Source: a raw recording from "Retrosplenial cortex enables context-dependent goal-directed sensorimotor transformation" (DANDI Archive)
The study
Thirsty head-fixed mice lick for water after a whisker deflection, rewarded in only one of two background noises, or after a tone, always rewarded. The authors ask how context changes cortical activity from sensation to movement.

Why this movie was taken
One of many sessions, not chosen for its content, in which a laser is aimed at one cortical site per trial to excite inhibitory neurons (VGAT-ChR2, inferred). Awake mouse, widefield view of the left dorsal cortex through the skull; no single cells. Anterior right, lateral up, midline along the bottom; top right corner outside the brain. jRGECO1a dF/F: brighter means more population calcium, but blood volume also alters brightness, and a bright spot under the laser is a light artefact. Pink noise (whisker not rewarded). Four 5 s trials are joined, so the picture jumps at 5, 10 and 15 s. Laser 1-2 s and 11-12 s (no stimulus; control site off left edge), 6-7 s (whisker; x 83%, y 60%), 16-17 s (tone; x 94%, y 89%). Only the tone trial has a lick response (~16.5 s, water); other movements are unlisted. 0.1 s per frame (5 averaged), 27.8 µm pixels, each pixel's 25th percentile subtracted, no haemodynamic correction.

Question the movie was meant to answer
Does cortical fluorescence change around each stimulus, laser period or lick, where and when, and do the trials differ?

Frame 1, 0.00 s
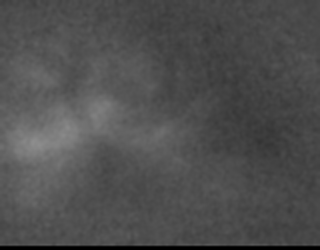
The dorsal cortex of this awake mouse is a sheet of connected areas: visual and retrosplenial cortex lie posteriorly, whisker and body somatosensory cortex more laterally and centrally, and motor areas for whisking and licking anteriorly. Spikes open calcium channels and jRGECO1a brightens as it binds the calcium, so each pixel pools the cell bodies, dendrites and axons of many neurons. In other work, a whisker deflection excites barrel cortex through the thalamus within tens of milliseconds, then whisker motor cortex. Licking recruits broad sensorimotor activity, and context can change whether the first leads to the second. Here pink noise tells the mouse that the whisker goes unrewarded, while the tone still earns water. The laser should drive GABAergic neurons to silence nearby excitatory cells, testing what a site contributes; the first laser period is a control off the cortex.

One second before that laser, the cortex is already unevenly active without a trial stimulus. Fluorescence is modestly raised in patches across posterior cortex, probably visual and parietal areas, with a weaker extension toward central, probably somatosensory, cortex, while anterior motor cortex is low. This probably reflects spontaneous activity or unlisted movement, though blood volume could contribute, and one frame cannot show whether it is rising or fading.

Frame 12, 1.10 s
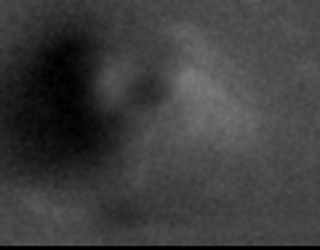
Spontaneous activity moves through the cortex before the laser comes on. Lateral-central cortex, probably barrel or neighbouring somatosensory cortex, brightens at 0.2 s, peaks as a compact focus at 0.4 s and falls below its surroundings by 0.6 s. This is fast enough to suggest a brief volley of population spiking followed by reduced firing; an unlisted whisker or body movement could have driven it. Posterior, probably visual, cortex stays active longer, so these areas are not simply rising and falling together.

By 1.1 s posterior cortex has dropped steeply, while a central band toward motor cortex is modestly raised. Stray laser light might have recruited posterior inhibitory neurons, even though the site is a control. However, posterior activity was already shrinking and medial, probably retrosplenial, cortex was low at 0.9 s, so a spontaneous lull is equally plausible. The speed favours neural change over blood volume alone; the repeat at 11 s can test a laser effect.

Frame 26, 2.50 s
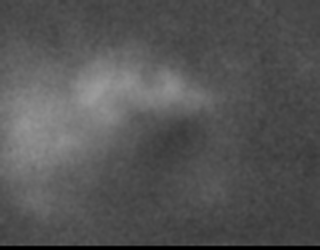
Posterior, probably visual, cortex stays suppressed through the laser second and escapes soon after it. It is still deeply low at 2.0 s, retains only a small trough at 2.3 s and is clearly raised by 2.5 s; the posterolateral strip beside it stays low without a break from 1.0 to 2.1 s. This timing strengthens the stray-light explanation: the off-cortex beam may excite posterior GABAergic neurons, which hold pyramidal cells down. In other mice whose GABAergic neurons are driven by light, silencing starts within milliseconds, spreads more than 1 mm and ends in rebound firing (PMC6892606). However, the visual trough partly fills at 1.2 and 1.4 s, spreads medially at 1.3 s and deepens again by 2.0 s, so ongoing activity must also shape it, and one trial cannot exclude a spontaneous lull.

Central, probably somatosensory, cortex is not silenced. It brightens from 1.0 s, peaks at 1.5 s and again as a compact focus at 1.8 s, drops by 2.0 s, then reactivates as a band joining the posterior recovery, perhaps with an unlisted movement. Anterior motor cortex rises only modestly. The second control trial must show whether the suppression and rebound repeat.

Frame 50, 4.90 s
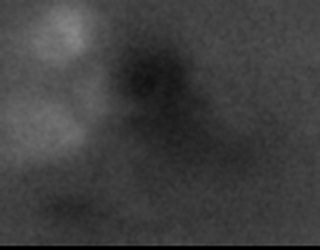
With no laser or stimulus, the cortex keeps cycling between local activation and lulls. Posterior, probably visual, cortex falls by 2.7 s, so the post-laser surge was brief, but it rises again from 3.1 s and stays high to 4.1 s. Probable somatosensory cortex flares at 3.3 s, fades by 3.7 s and rejoins the posterior activity at 4.1 s. Visual cortex then drops at 4.3-4.5 s while activity shifts toward a more anterior central patch and medial, probably retrosplenial, cortex falls; it refills at 4.6-4.7 s as a posterolateral focus, perhaps auditory or lateral visual cortex, lights up.

By 4.9 s that focus is fading and central cortex has abruptly become deeply low, with the trough reaching toward motor areas. Such opposing changes probably reflect shifting thalamic and corticocortical drive, perhaps with unlisted movement; decaying calcium after a volley or blood volume could deepen the trough. Cortex can therefore fall quiet without light, but the unlit lulls seen so far last a few tenths of a second at most, whereas posterolateral cortex stayed low for the whole laser second. Depth alone does not make the first posterior drop spontaneous.

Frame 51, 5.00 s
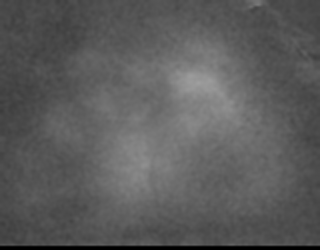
A new trial begins here, so the cortex did not refill its central trough in 0.1 s; the frames come from different moments in the session. One second before the whisker deflection and laser, this cortex is already broadly active. Fluorescence is highest in an anterolateral-central band, probably forelimb or orofacial somatosensory cortex, with a second patch more medially, perhaps hindlimb or trunk cortex. Posterior visual areas are only weakly raised, unlike at the start of the first trial.

Activation across several probable body areas suggests an unlisted movement, such as a postural shift or grooming-like paw motion, feeding sensory input back through the thalamus. Paired light and dark edges at the anterolateral margin would fit slight brain motion, but arousal or blood volume could also raise the signal. Frontal cortex around the coming laser site is mildly raised, so any whisker response or silencing at 6 s must be judged against this active starting state.

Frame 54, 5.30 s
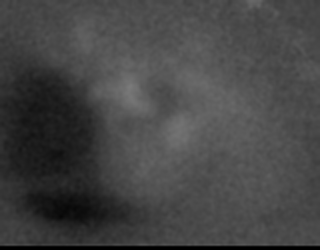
Posterior cortex falls into a deep lull although no laser or stimulus is on. A strip near the midline, probably retrosplenial cortex, drops first at 5.1 s. Probable visual cortex follows at 5.2 s and plunges by 5.3 s, with a sharp anterior edge that may follow an area border. Many excitatory cells have probably gone quiet together as recurrent and thalamic drive lapsed, like the synchronous down-states described in quiet wakefulness. Calcium then clears faster than blood volume usually changes.

Elsewhere the active pattern breaks up. The anterolateral band fades, so any movement driving it may be ending, while two compact foci persist or emerge by 5.3 s: one lateral-central, probably in barrel cortex, the other more medial, perhaps in limb cortex.

This unlit collapse shows that posterior cortex can fall quiet on its own, so a brief posterior dip during the coming laser cannot by itself be credited to light. It is not yet a match for the first laser period, though: it is only 0.1-0.2 s old, and the posterolateral strip that stayed low throughout that period is not suppressed here.

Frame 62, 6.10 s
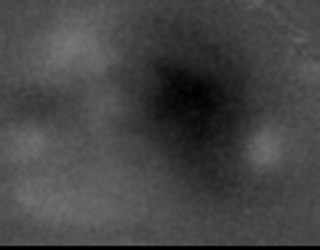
Central, probably tongue-jaw and neighbouring somatosensory, cortex is dipping before the whisker moves, then falls sharply as stimulus and laser begin. Posterior cortex recovers by 5.4 s, probably as excitatory cells resume firing together, but visual areas dip again at 5.5 and 5.8 s. Meanwhile central activity flickers between small foci, with a medial one, perhaps limb cortex, at 5.8 s. A shallow trough, 1 to 1.5% below baseline, lies lateral and anterior to these foci from 5.6 s, probably where excitatory firing has lapsed.

At 6.0 s this trough roughly doubles in depth just as the first faint laser artefact appears at the frontal target, and it is slightly deeper by 6.1 s. The shallow phase predates the light; the sharp fall does not, and light-driven GABAergic neurons can silence their surroundings within milliseconds (PMC6892606), so inhibition may have seized a lull already under way. The compact frontal spot is artefact, which hides whether the target itself is silenced.

The whisker deflection has evoked no clear new focus in barrel cortex: probable whisker areas gain little more than 1%, which many unlit moments match. A posterolateral patch near auditory cortex strengthens from 6.0 s, so a sensory contribution, perhaps stimulus sound, is possible.

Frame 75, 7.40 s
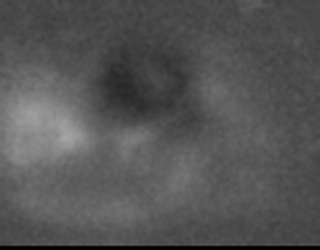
Central, probably somatosensory, cortex is held in a deepening lull through the laser second, then released over about 0.3 s once the light stops. Tongue-jaw somatosensory cortex stays more than 2% below baseline from 6.0 to 7.2 s, and the trough grows medially and posteriorly from about 1 to 3 mm² by 7.0 s. It shrinks from 7.1 s; by 7.4 s medial foci, perhaps limb cortex, are mildly active, though a lateral-central core is still slightly low. The persistence and release suggest that laser-driven GABAergic neurons in frontal cortex silenced excitatory cells that normally help drive sensorimotor cortex. A shallower lull preceded the light, so ongoing activity may have helped, and this is one trial. The trough is centred roughly 1.4 mm from the target and its edge lies within 0.5 mm of it; other work finds inactivation more than 1 mm beyond the light through lost excitation (PMC6892606). The target shows no trough once the artefact goes, so local silencing is unproven.

A faint lateral-central patch at 6.2-6.3 s could be a late whisker response in barrel cortex, but is gone by 6.4 s.

Probable visual cortex grows from a focus at 6.1-6.3 s to a broad active zone that outlasts the laser, so cortex is not silenced everywhere.

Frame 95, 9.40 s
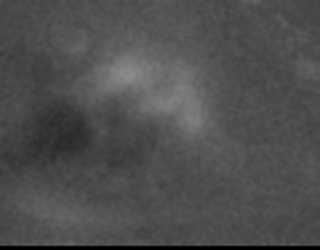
With laser and whisker stimulus over, the cortex returns to rapid bursts and lulls. A compact patch in the middle of the former trough, probably barrel cortex, fires at 7.5 s and is quiet by 7.6 s; half a second after the light it could be rebound, but one brief volley cannot show that. Medial posterior, probably retrosplenial, cortex collapses at 7.7 s, with low activity curving laterally around a still-active central patch, recovers by 7.9 s and dips again at 8.1 and 8.7 s.

From 7.9 s probable barrel and more anterior orofacial cortex activate around a quiet core, which fills by 8.3-8.4 s as the two areas flare together. Probable visual cortex meanwhile falls to or below baseline. The flare is gone by 8.7 s, then returns with a broader anterior centre at 9.0-9.1 s; by 9.4 s only a central arc remains and probable visual cortex is low.

Paired flares suggest shared thalamic or corticocortical drive, perhaps from unlisted whisking or paw movement. They come too late for simple rebound. The unlit lulls here last about 0.1-0.2 s, so none matches the trough that spanned the laser second, which keeps the laser the likeliest cause of its length.

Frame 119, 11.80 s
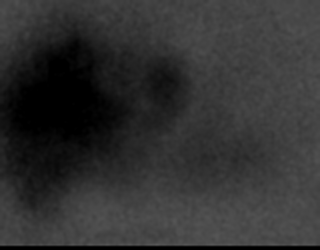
Posterior cortex collapses as soon as the second off-cortex control laser starts, and the posterolateral part stays down throughout it. The new trial opens active at 10.0 s: an anterolateral-central band, probably forelimb or orofacial cortex, is raised beside a quiet patch in probable barrel cortex. That patch gives way to a compact focus at 10.6-11.0 s, perhaps from unlisted whisking or paw movement. A broader, more anterior burst dominates at 11.3-11.5 s, but is gone by 11.8 s.

Probable visual and posterolateral cortex are falling at 11.0 s and clearly low at 11.1 s. Visual cortex partly refills at 11.2 s, drops again at 11.3 s together with retrosplenial cortex, and partly refills at 11.4-11.5 s; posterolateral cortex never recovers. By 11.8 s the trough engulfs most posterior cortex, with a separate compact trough in probable barrel cortex.

The first control period showed the same sequence: a drop 0.1 s after onset, partial refilling at 0.2 s, another drop with retrosplenial cortex at 0.3 s, and lasting posterolateral suppression. Such time-locking is hard to credit to chance and strongly favours stray light driving posterior GABAergic neurons, so this site is a poor control. Spontaneous rhythms probably shape the refilling, and vessel dilation could deepen the late trough.

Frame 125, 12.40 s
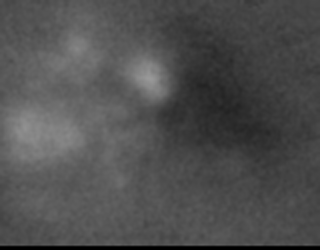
Probable barrel cortex fires a strong, local burst while posterior cortex is still deeply quiet. Its compact trough reverses to a raised focus by 11.9 s, peaks at 12.0 s, fades by 12.3 s and reignites as a smaller focus at 12.4 s. A reversal within 0.1 s fits a synchronous spike volley, perhaps thalamic input from unlisted whisking; blood volume would be too slow. It starts before the laser ends, so it is not a post-laser rebound.

Posterior cortex recovers mainly after the light. Its trough is only somewhat smaller at 12.0 s; posterolateral and medial-posterior patches brighten at 12.1 s while retrosplenial and limb areas nearer the midline dip, and the visual core fills by 12.3 s, as if firing reinvades from its edges. Probable visual cortex is active by 12.4 s. In the first control trial, too, posterior cortex refilled 0.2-0.4 s after the light and overshot, as expected when driven inhibition stops. Two matching recoveries strengthen the stray-light explanation; the early shrinkage shows that ongoing activity also contributes. Meanwhile central cortex toward motor areas sinks into a new lull without light.

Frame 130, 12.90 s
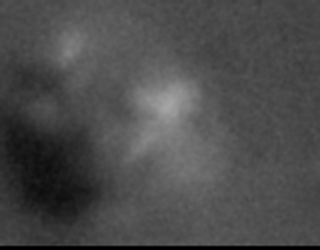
Central and posterior cortex swap states within half a second, with no laser or stimulus on. The central lull deepens and by 12.6 s has swallowed the barrel-cortex burst, while probable visual cortex stays strongly active. Firing then returns from the lateral side: two foci, probably barrel and a more anterior somatosensory area, light up at 12.7 s, leaving only a medial core low. They fade by 12.8 s, and by 12.9 s a new burst occupies central, perhaps limb, cortex where the trough had been deepest. This edge-first refilling fits excitatory cells recruiting quiet neighbours, though thalamic input from an unlisted movement could do the same.

Visual activity meanwhile shrinks to a lateral remnant by 12.8 s, and posterior cortex plunges by 12.9 s, after a faint medial dip from 12.5 s. Such reversals are too fast for blood volume alone. The new posterior lull, 0.9 s after the light, is a spontaneous down-state, but it spares posterolateral cortex, which both control lasers held low. The central lull lasted only about 0.3 s, far shorter than the one under the frontal laser. Brief unlit lulls therefore do not explain the sustained laser-period ones.

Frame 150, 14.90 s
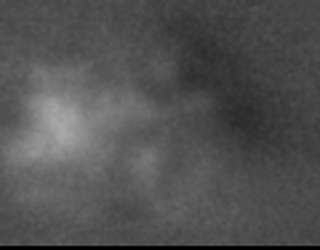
Medial and lateral cortex change partly independently, with the laser long off and no stimulus. By 13.2 s the posterior lull has moved laterally while its medial part has refilled, and much of the central burst has already gone quiet; by 13.4 s the whole sheet is near baseline. At 13.6-13.9 s probable visual, barrel and more anterior somatosensory areas brighten together, peaking at 13.8 s. Medial posterior, probably retrosplenial, cortex is low at 13.6 and 13.9 s but mildly raised between, so it follows its own faster rhythm rather than simply opposing the lateral areas. By 14.2 s the broad activation has collapsed, and the medial strip is raised at 14.3-14.6 s. Corticocortical links probably bind the lateral areas; unlisted movement could drive their shared phase.

A broad lull then covers central cortex toward motor areas from 14.4 to 14.6 s beside a compact burst in probable barrel cortex. By 14.9 s its core has partly refilled and visual cortex is strongly active. This unlit lull occupies ground like that under the frontal laser, so sensorimotor cortex can fall quiet together unaided. It is about half as deep and lasts only a few tenths of a second, however, so it does not account for that trough.

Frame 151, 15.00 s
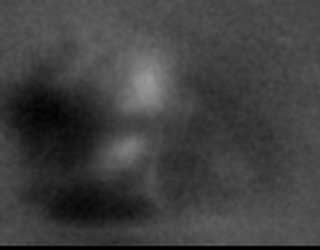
The tone trial opens here, so the posterior cortex did not collapse within 0.1 s; this is another moment in the session. One second before tone and laser, much of posterior cortex is already in a deep lull. Probable visual cortex forms one trough and medial, probably retrosplenial, cortex another, so excitatory cells in both have probably fallen quiet after earlier firing. Meanwhile two compact foci stay active beside them, one probably in barrel cortex and one more medial, perhaps trunk or parietal cortex, as if local thalamic or recurrent drive, perhaps from unlisted whisking or posture change, escapes the lull.

This unlit lull again shows that posterior cortex can fall silent on its own, but one moment cannot show how long it lasts. Posterolateral cortex is not suppressed as it was in both control periods, so the pattern differs from theirs. Blood volume may deepen it; a faint vessel-like line shows that vessels or slight brain motion contribute. Frontal cortex, including the coming laser site, is near its surroundings, so a lick-related rise or silencing there starts from a fairly neutral state. Posterior recovery after the tone would not by itself show a sensory response.

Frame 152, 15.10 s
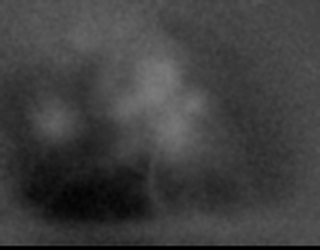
Probable visual cortex begins firing again at the core of its lull, 0.9 s before the tone and laser. In 0.1 s its darkest part has become a compact, mildly raised focus still ringed by quieter tissue. Many excitatory neurons have probably fired together, driven by a thalamic volley or local recurrent excitation; blood volume would change too slowly. The refilling seen near 12.3 and 12.7 s seemed to start at the edges, but this recovery starts inside the trough, so neighbours creeping inward are not the only way out of a lull.

Medial posterior, probably retrosplenial, cortex instead stays silent, and its trough spreads laterally and anteriorly as the neighbouring medial focus fades. The barrel-cortex focus dims while activity extends anteromedially into new patches, perhaps limb cortex, through corticocortical recruitment or an unlisted movement. A quiet midline beside active lateral cortex was also seen at 13.6 and 13.9 s. Posterior recovery is thus under way before either stimulus or light.

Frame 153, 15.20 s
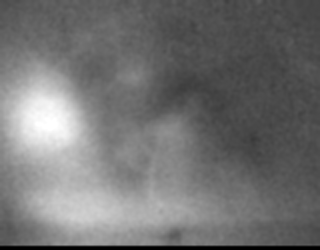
Probable visual cortex ignites into an intense burst, and medial posterior, probably retrosplenial, cortex follows within 0.1 s. The burst grows from the small focus that reappeared at 15.1 s, while the deep medial trough becomes a raised band along the midline that weakens toward the front. The order suggests that visual neurons fired first and recruited retrosplenial cells through their mutual connections, or that thalamic input drove both. Excitatory cells often fire together when leaving a down-state, because many are ready to spike at once. A sign reversal this fast needs spiking; blood volume is too slow.

Lateral-central activity collapses as the posterior cortex ignites, leaving a trough where its anterior patch was, with only a weaker, more medial remnant.

Visual and retrosplenial cortex now rise together, so the medial-lateral opposition I described is not fixed. With tone and laser still 0.8 s away, the burst shows that strong posterior rebound needs neither, although an unlisted movement or visual input could have triggered it.

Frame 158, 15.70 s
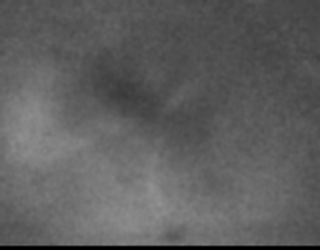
The posterior burst burns out and activity passes to neighbouring areas before tone or light. Probable visual cortex fades steadily from 15.2 s, while retrosplenial cortex holds until 15.3 s, then drops sharply by 15.4 s. After a synchronous volley, adaptation and recruited inhibition probably stop excitatory firing, and calcium then clears.

Probable barrel cortex fires a compact burst at 15.3 s, weakens by 15.4 s and is engulfed by a trough by 15.5 s. So brief a volley suggests thalamic input, perhaps from unlisted whisking, or input from the posterior burst. A more medial patch, perhaps limb or parietal cortex, strengthens at 15.3 s, stands out by 15.4 s, spreads toward the midline by 15.5 s and fades by 15.7 s. Meanwhile the lateral-central trough shifts posteriorly across probable barrel cortex, so the lull itself travels.

At 15.7 s posterior and medial cortex remain raised, barrel cortex is near baseline, and frontal cortex, below baseline at 15.1 s, is now mildly raised. That is the state the tone will probably meet 0.3 s later, if it does not change again first.

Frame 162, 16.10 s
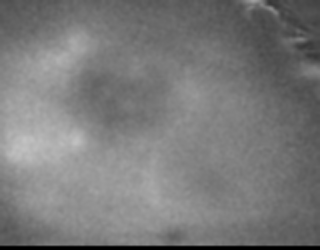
The tone meets an already active visual cortex, then much of the dorsal cortex rises together. Probable visual cortex strengthens from 15.8 s, before the tone, so its activity cannot be credited to the sound. Medial posterior, probably retrosplenial, cortex does not hold the state I predicted: it sinks by 15.9 s and is refilling by 16.0 s.

A posterolateral patch that was low at 15.9 s is faintly raised at 16.0 s and clear by 16.1 s. It may be auditory or neighbouring association cortex excited through the auditory thalamus. The concurrent rise across medial and central cortex, sparing a shrinking trough in probable barrel cortex, could reflect arousal and preparation for the rewarded lick, still about 0.4 s away. Early movement may contribute, since tissue edges outside the brain appear to shift, though stray light could add a uniform offset.

No comparable rise followed the unrewarded whisker by 6.1 s, and the frontal target shows no trough, so local silencing is unproven.

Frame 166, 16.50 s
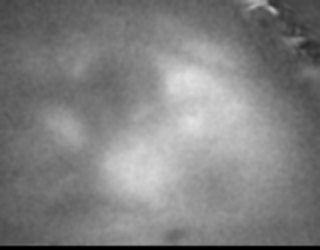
Sensorimotor cortex takes over as the mouse moves from hearing the tone to licking. By 16.2 s two centres brighten together: an anterolateral one, probably forelimb and orofacial cortex, and a medial one, probably hindlimb or trunk cortex. Both strengthen, and by 16.5 s the anterolateral activity forms a broad band reaching toward motor areas. This rise precedes the registered lick by about 0.3 s, so it probably combines motor preparation with sensory feedback from early jaw, tongue or postural movement; water reward cannot have started it. Similar unlit bands at 5.0 and 10.2 s favour movement over a tone-specific signal.

Probable barrel cortex stays low, so recruitment is selective. Visual cortex weakens mainly between 16.4 and 16.5 s, leaving a small focus; this fall under continuing light weakens my uniform stray-light explanation.

The whisker trial instead had a central lull, but stimulus, laser site and starting state also differed. Frontal cortex near the target is dimmer than the band without a distinct trough, so any inhibition there did not prevent wider recruitment or the lick.

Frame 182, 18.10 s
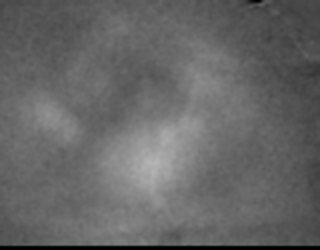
Sensorimotor cortex stays engaged after the lick, and the strongest activity shifts from anterolateral to medial areas. Probable orofacial and forelimb cortex peaks near 16.6 s and remains strongly active to 17.6 s, consistent with tongue and jaw feedback during drinking, then fades. Medial, probably hindlimb or trunk, cortex condenses into a focus by 16.7 s, then surges and spreads anterolaterally to a broad peak at 17.4-17.6 s, where the display saturates, before weakening sharply by 18.1 s. Its growth during the light argues against simple post-laser rebound; a postural movement is likelier, since tissue-edge shifts outside the brain largely subside by 18.1 s as the burst ends. Reward or arousal could add to it.

Probable visual cortex falls to baseline at 16.8 s, recovers at 16.9 s, falls again at 17.0 s and refills by 17.3 s, while a medial posterior strip, probably retrosplenial, follows the first swings and then rises. These dips are brief and alternate with recovery under unbroken light, unlike the lasting posterolateral suppression in both control trials; visual cortex also stayed active under the whisker-trial laser. They are therefore more likely ongoing cortical dynamics or movement effects than direct silencing.

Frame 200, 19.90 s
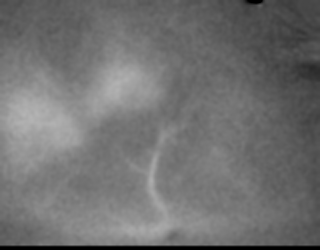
Two processes now overlap: spiking shifts back to posterior and lateral cortex, while blood flow probably changes in a draining vein. As the medial burst, probably hindlimb or trunk cortex, fades, a smooth, branching vessel reaching the midline emerges from 18.3 s. Its contrast over neighbouring tissue grows about fourfold, from 0.3% at 18.1 s to 1.3% by 19.9 s, a slow, steady change unlike the sub-second swings of spiking. Active cortex dilates its arterioles, so oxygen-rich blood probably reached this vein and absorbed less red fluorescence. Narrowing could also brighten it; a brain shift should leave paired light and dark edges, and none flanks it.

Probable visual cortex weakens at 18.7 s, then fires strongly from 19.0 s. Probable barrel cortex joins it, fades and reignites by 19.9 s, perhaps with whisking. Just anterior, a somatosensory patch falls to a trough at 19.3 s that is nearly filled by 19.9 s, another brief lull without light.

Tissue edges outside the brain settle into a new position by about 18.4 s and then stay still, so the movement that accompanied the burst seems to be over. Late visual activity cannot be simple post-laser rebound.

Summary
Dorsal cortex behaves here as coupled areas whose excitatory cells fire together and then fall quiet, probably through adaptation, inhibition and shifting thalamic drive. jRGECO1a reports this population calcium, with blood adding slower changes. Without stimulus or light, lulls and bursts are brief: probable visual and retrosplenial cortex collapsed at 5.3 s, and visual cortex went from deep lull to intense burst between 15.0 and 15.2 s. Probable barrel cortex fired brief local volleys, as at 12.0 and 12.4 s, while central cortex had its own lulls (4.9, 12.4-12.6, 14.4-14.6 s).

Laser-period lulls last longer. Posterior cortex dropped within 0.1 s of both control lasers, its posterolateral part stayed low throughout, and it recovered within 0.2-0.4 s of the light ending. During the whisker trial, a shallow central lull deepened sharply as the light came on, grew until 7.0 s and was released over about 0.3 s. After the tone, probable auditory cortex rose first, then forelimb-orofacial and medial body areas before the 16.5 s lick. Activity became mainly medial at 17.4-17.6 s, then visual and barrel cortex were active by 19.9 s while a vessel brightened.

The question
The movie answers partly. Fluorescence changes in every trial, and the trials differ. The tone is followed within 0.1 s by a rise in probable auditory cortex, then by a sensorimotor rise from 16.1 s that spans the lick and peaks medially at 17.4-17.6 s. Preparation, movement and reward cannot be separated within that rise, and weaker similar bands appear at 5.0 and 10.2 s. The whisker evokes no clear response; small changes at 6.0-6.3 s are only possible ones.

Laser effects are likely in three trials. Posterolateral cortex was more than 1% below baseline throughout both control laser seconds and never in unlit frames, so the control beam probably reached cortex. Under the frontal laser, tongue-jaw somatosensory cortex stayed more than 2% low for 1.3 s, against 0.2 s at most without light. Unlit lulls can be as deep but not as long. Similar laser-long troughs occur in other sessions. Artefact hides the whisker-trial target, and the tone-trial target shows no trough, so silencing at either target is unproven. With one trial per stimulus and different starting states, context effects cannot be tested.

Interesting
1. Probable visual and retrosplenial cortex fell quiet in nearly the same territories at 5.3 s that ignited together at 15.2 s; the burst covered about nine-tenths of the earlier trough. They may form a module that switches as a unit. The match is clear; the mechanism is uncertain. Many spontaneous events, aligned to an area map, with silicon-probe recordings and pupil tracking, would test it.

2. The off-cortex control laser seems to act on posterior cortex: both trials show a drop at 0.1 s, partial refilling at 0.2 s and another drop, with retrosplenial cortex, at 0.3 s. Stray light exciting GABAergic neurons is the likeliest cause. I am fairly confident of the effect, less of the route. Shielding the beam, or repeating it in mice without ChR2 with known laser timing, would test it.

3. A branching vessel brightened steadily from 18.3 s, after the medial burst, to 19.9 s. It probably drains oxygen-rich blood, which would mean blood also shapes the slow signals. I am confident it is a vessel, less so of the cause. Two-wavelength reflectance imaging would separate oxygenation from vessel calibre or movement.

